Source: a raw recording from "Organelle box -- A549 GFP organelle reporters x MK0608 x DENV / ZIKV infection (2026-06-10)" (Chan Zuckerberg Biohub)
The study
Live human lung adenocarcinoma A549 cells, each well carrying one GFP organelle marker and one mCherry virus reporter, are filmed with or without dengue or Zika virus, and with MK-0608 (a chemical inhibitor of viral genome replication) or its solvent DMSO.

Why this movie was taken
It is one field of many, not chosen for what it shows. Well D1 received dengue virus and 30 µM MK-0608; other wells with this marker are uninfected with drug, uninfected with DMSO, and dengue with DMSO. Top left: GFP-SEC61B (endoplasmic reticulum). Top right: label-free phase, one plane. Bottom left: mCherry pAL40, a dengue infection sensor; from general knowledge, not the record, such sensors are anchored in the endoplasmic reticulum and move to the nucleus once cut by the viral protease. Bottom right: merge, GFP green, mCherry magenta. Spinning-disk confocal, 0.352 µm per pixel. Four frames at 0, 6, 12 and 18 h after the first; filming began a few hours after virus was added, dose not given. GFP is a maximum projection that may not span the cells' depth. Gamma 0.7; bright parts can saturate; bleaching, drift and focus are uncorrected. Cells can move, divide or detach unseen between frames.

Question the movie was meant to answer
Do the sensor, the endoplasmic reticulum marker and the cells change over 18 h with virus and drug present, and how?

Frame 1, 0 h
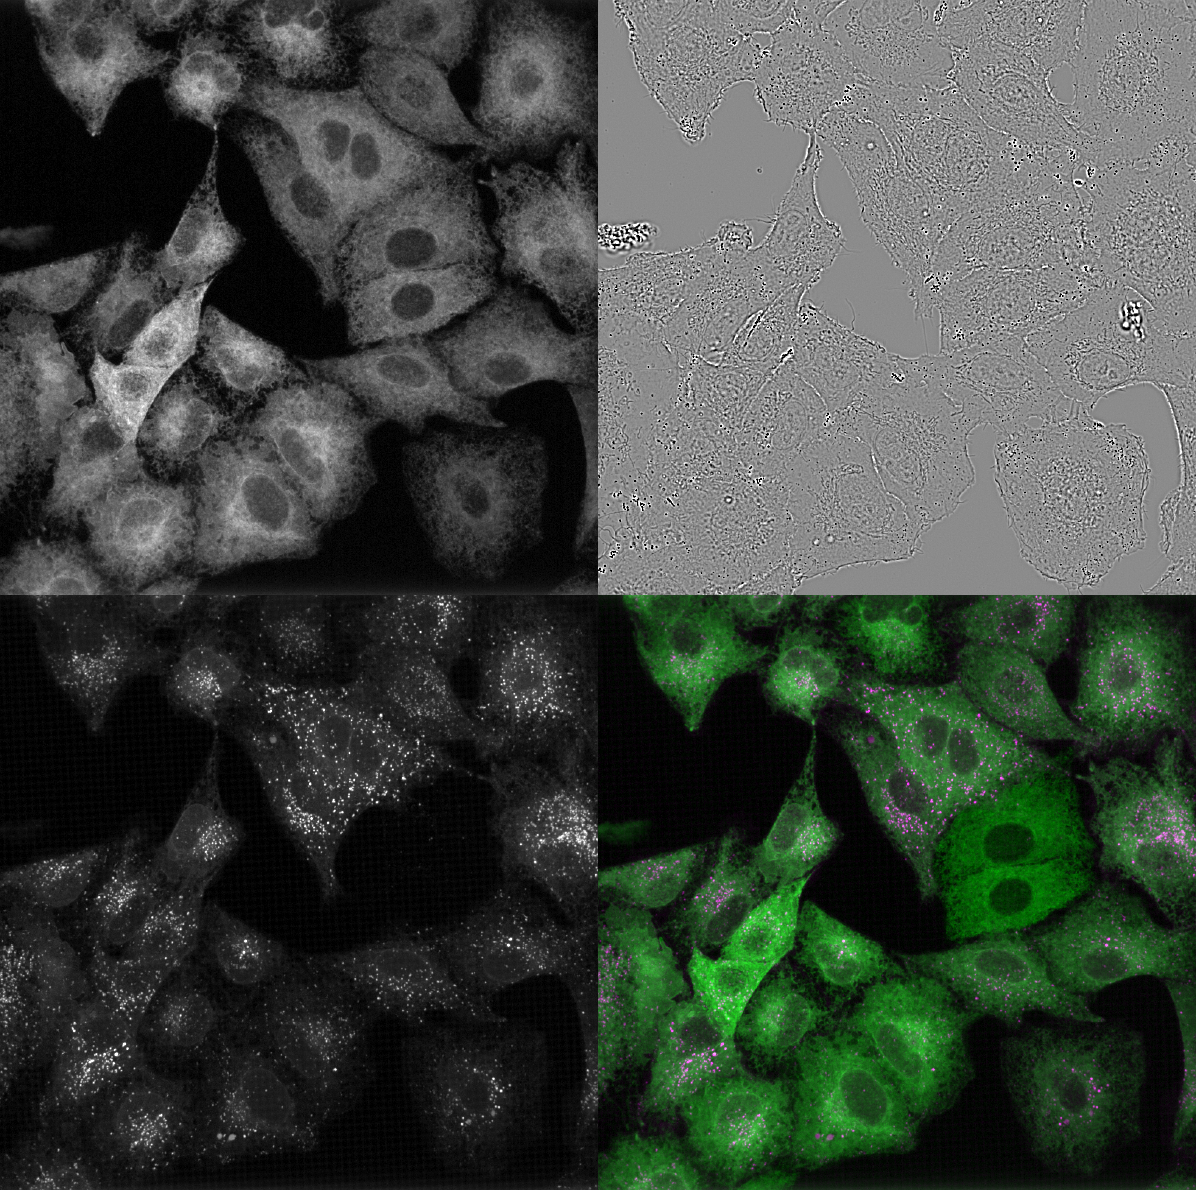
These A549 lung cancer cells carry GFP-SEC61B, a subunit of the translocon that feeds new proteins into the endoplasmic reticulum (ER). Dengue depends on that membrane: its RNA is translated there into one polyprotein, which the viral NS2B-NS3 protease helps cut, and replication complexes form in remodelled ER. The pAL40 sensor should release mCherry to the nucleus once that protease accumulates. MK-0608, a nucleoside analogue, should block copying of the genome, though not entry or translation of incoming RNA, so the test is whether too little protease builds up to trip the sensor.

A few hours after virus was added, the cells look spread and adherent, with no sign of widespread damage. Their ER surrounds dark nuclei and thins into a lacy periphery, without an obvious collapsed or condensed mass. Nuclei show no clear mCherry filling, so there is no evidence of sensor cleavage yet. Most sensor signal sits in puncta, often clustered beside the nucleus, over a faint cytoplasmic haze; these are probably lysosomes, where mCherry resists degradation, rather than viral structures. Two adjacent cells have SEC61B but almost no sensor, so they could not report infection. Expression of both markers varies between cells, and at least one cell appears binucleate.

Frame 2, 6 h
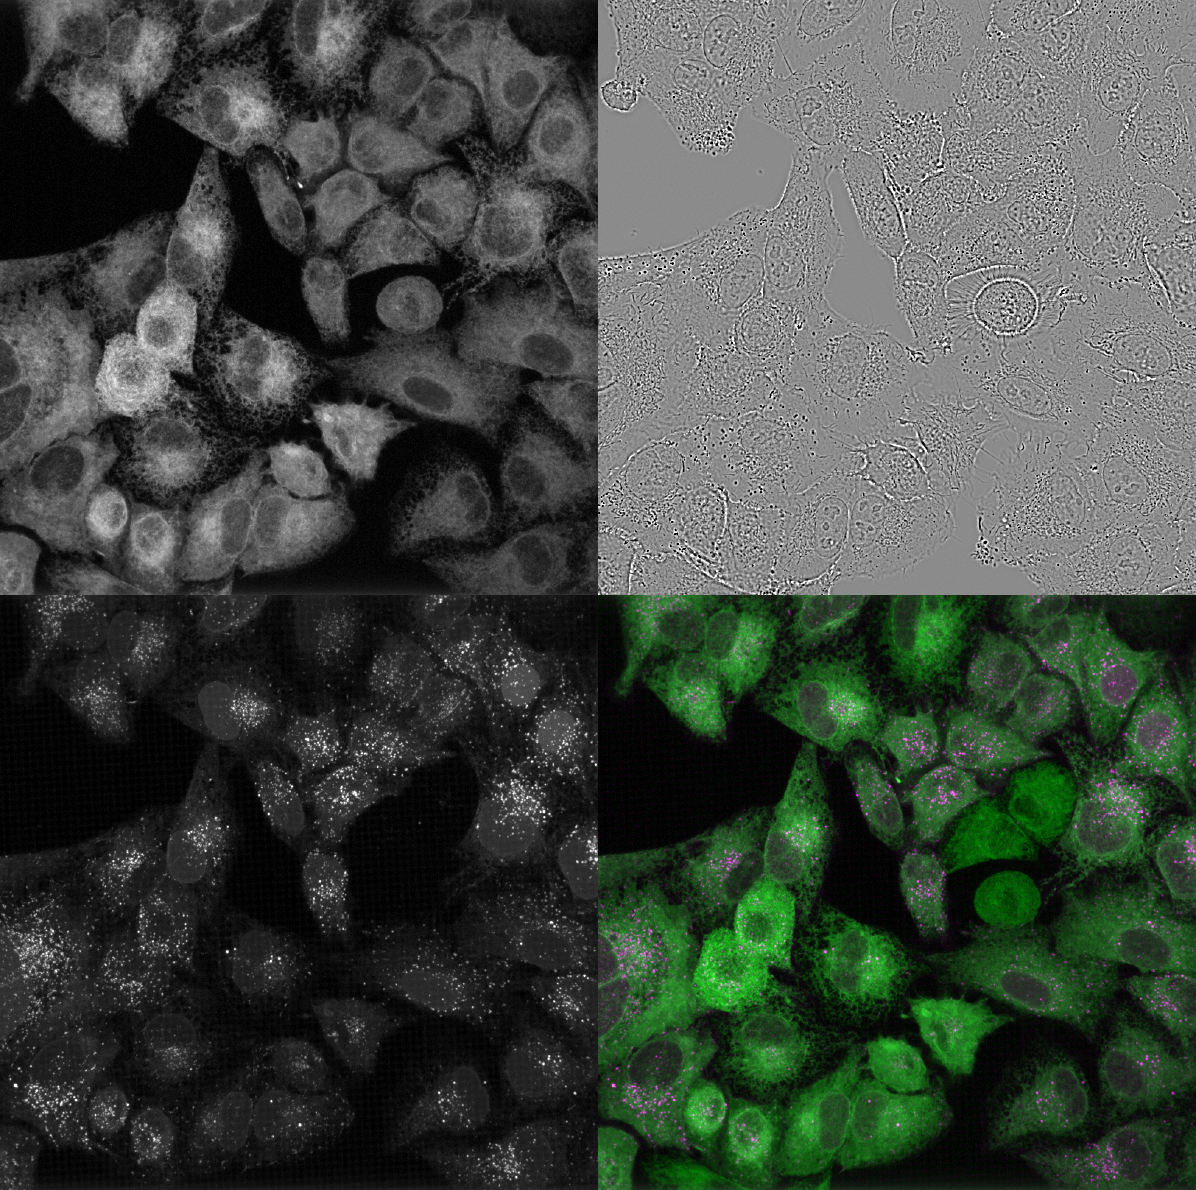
Two neighbouring cells now hold diffuse mCherry in the nucleus, the first clear sensor cleavage. Both nuclei are two to three times as bright as the cytoplasmic haze around them. A few others look slightly brighter than their cytoplasm, but not convincingly: one with a smooth nucleus is no brighter than at 0 h. Nearly all remain dim. Cleavage by viral protease is the likely cause, because fields from uninfected wells, with the drug or with solvent, fill no nuclei. The protease could come from incoming genomes or from replication the drug failed to stop. A dengue field without drug already has about a dozen filled nuclei at this time, so MK-0608 is probably holding protease down. The puncta persist, still mostly beside nuclei, and uninfected cells have them too, so they do not report infection.

The population is also proliferating. The two sensor-poor cells have become three: one probably divided, while another has rounded up, held by radial retraction fibres, probably entering mitosis. Five small puncta-rich cells replace the large binucleate cell and its neighbour, probably through unseen divisions. Thus neither virus nor drug has stopped cycling here. SEC61B still marks perinuclear ER and a lacy periphery, without obvious collapse.

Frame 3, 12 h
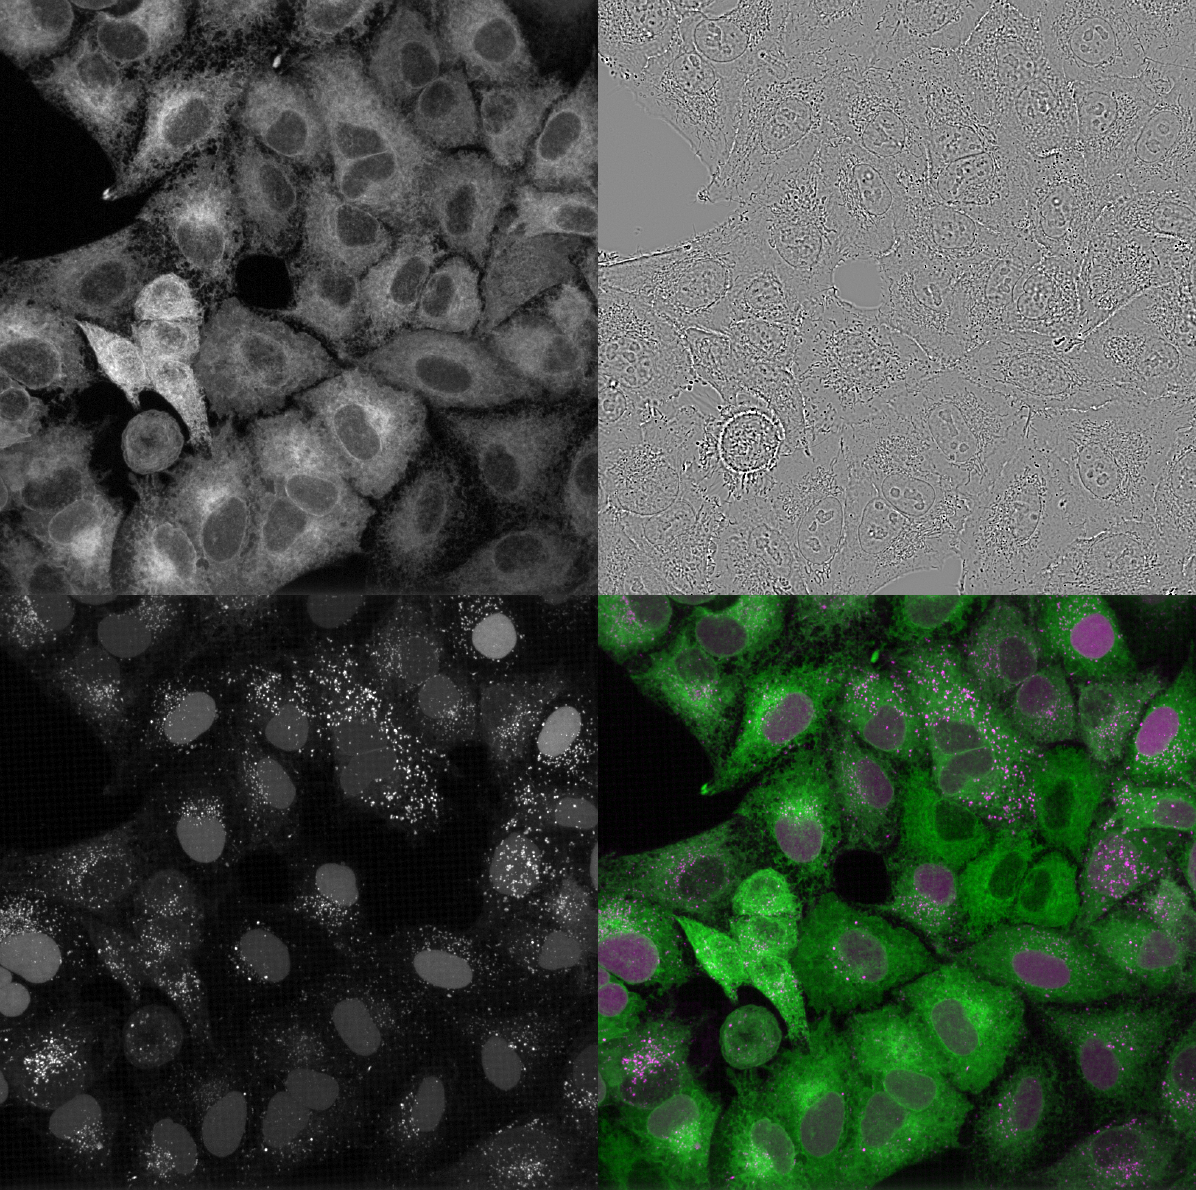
Sensor cleavage has become widespread despite MK-0608. About 25 nuclei now fill evenly with mCherry, roughly two-thirds of those in sensor-expressing cells, while the haze around them is often fainter. Whole-field mCherry has risen only as cells cover more of the field, which points to sensor moving from ER to nucleus rather than being made in greater amounts. Infection is needed for this: uninfected fields fill no nuclei with or without the drug. Viral protease has therefore probably accumulated, because replication escaped the drug or because protease from incoming genomes kept cutting. The nucleus can accumulate released mCherry, so little enzyme may suffice. The drug still seems to restrain the virus, since a dengue field without it has about 40 filled nuclei by now.

The response is uneven: the brightest SEC61B cells and a puncta-rich pair of adjoining nuclei show little nuclear filling. That pair lies in one large cell where small puncta-rich cells stood at 6 h, so two incompletely separated daughters may have rejoined. Puncta persist even beside filled nuclei, fitting a separate, probably lysosomal, pool.

Cycling continues. The three sensor-poor cells are now four, supporting the earlier mitosis reading, and the bright SEC61B pair has apparently become four. Another cell has rounded up with retraction fibres. Cells have spread into much of the central gap, and their ER remains lacy, without obvious collapse.

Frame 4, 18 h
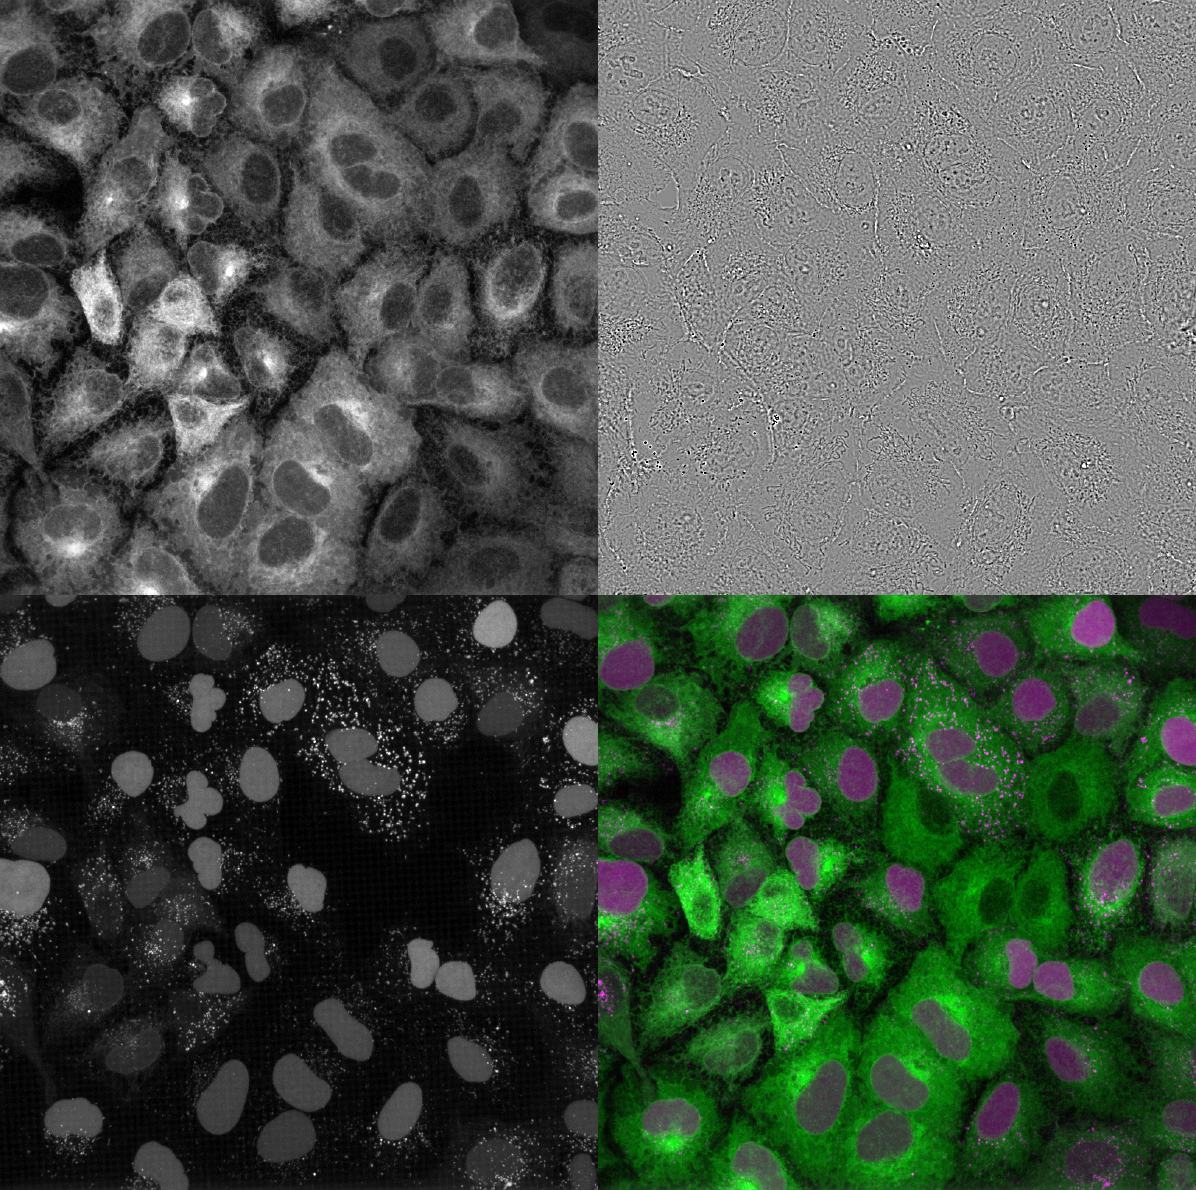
The ER is now reorganising in a subset of cells, the first structural change that looks like established infection. In five compact cells, SEC61B gathers into a mass beside the nucleus with an intense core about 4 µm across, and the nucleus is lobed or indented around it. A neighbour with a rounder nucleus has a smaller core, and a few large spread cells also pile SEC61B against the nucleus. The five lobed nuclei all hold mCherry. Flaviviruses are known to concentrate ER into perinuclear replication compartments (PMC10754076), so these may be such sites. Infected cells without the drug show similar dense masses, already at 12 h, whereas uninfected cells have softer juxtanuclear ER without this pattern of compact cores. That ties the masses to infection and suggests some replication under MK-0608, though no viral RNA is seen. Whether the mass bends the nucleus is less sure, because some uninfected cells also have indented or lobed nuclei.

Sensor cleavage has spread further, to about 38 nuclei: the puncta-rich adjoining nuclei, dim at 12 h, are now filled, and filled cells show little cytoplasmic haze. Among the four brightest SEC61B cells, one or two nuclei now show weak mCherry while the others stay dim, so their response may be late rather than absent. The four sensor-poor cells remain uninformative.

The rounded cell is gone, probably replaced by two nearby sensor-dim daughters. Cells have almost closed the gaps, with no widespread death.

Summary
Dengue virus translates its genome at the ER, and its protease should cut ER-anchored pAL40, freeing mCherry to enter the nucleus. MK-0608 should limit protease by blocking genome copying. At 0 h, GFP-SEC61B marks a lacy ER around dark nuclei, while mCherry lies mostly in puncta over a faint haze and no nucleus is clearly filled. By 6 h two nuclei hold clear diffuse mCherry. By 12 h about 25 are evenly filled, roughly two-thirds of those in sensor-expressing cells, and by 18 h about 38, with faint cytoplasmic haze. Total mCherry per cell-covered area stays nearly constant, so released sensor is being redistributed. Also at 18 h, five compact cells gather SEC61B beside an indented or lobed, mCherry-filled nucleus, each with a core about 4 µm across, and a few spread cells pile ER against the nucleus; most others keep a lacy ER. The population continues to cycle: cells round up at 6 and 12 h, sensor-poor cells go from two to three to four, and cells nearly close the gaps by 18 h without evident widespread death.

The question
Largely answered. All three change. The sensor moves into most nuclei of sensor-expressing cells, the ER condenses beside the nucleus in a minority, and the cells divide and grow crowded. The sensor change depends on infection: three uninfected fields, two with drug and one with solvent, fill no nuclei over 18 h. This excludes the drug alone and ordinary clipping as its cause. A dengue field without drug responds earlier, with about 12, 40 and 45 filled nuclei at 6, 12 and 18 h, against 2, 25 and 38 here and 1, 20 and 43 in a second field of this well. Its dense ER masses are also earlier and commoner. The drug therefore appears to delay infection more than prevent it, although one untreated field, with differing cell density, cannot fix the size of the effect. Partial inhibition is plausible, since reported half-effective doses against flaviviruses are 5 to 15 µM (PMC4862633) and 30 µM is only a few times higher. Incoming genomes may supply some protease; the ER masses favour some replication, but no viral RNA is seen. Six-hour gaps leave onset and cell identities uncertain.

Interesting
1. Lobed nuclei curve around dense SEC61B cores at 18 h. Similar dense masses appear by 12 h in untreated infection, so they go with infection; resemblance to perinuclear replication compartments (PMC10754076) is suggestive. Because some uninfected nuclei are also lobed or indented, whether the mass bends the nucleus is uncertain. Stain double-stranded RNA, NS3, lamin and centrosomes across all four conditions, with faster imaging.

2. The brightest SEC61B cells, apparently a family of two growing to four, lag the rest: dim at 12 h, and one or two weakly nuclear at 18 h. They may be infected late, express too little sensor or have divided recently, resetting nuclear signal. Confidence is low with so few cells. Sort by SEC61B level and measure viral RNA, NS3 and total sensor.

3. Bright mCherry puncta persist beside filled nuclei and also occur in uninfected cells, so part of the sensor probably sits where viral protease cannot release it. mCherry is known to keep fluorescing in lysosomes (PMC3931630), but their identity here is a guess. Co-stain LAMP1, and test whether blocking autophagy or lysosomal acidification alters the puncta.

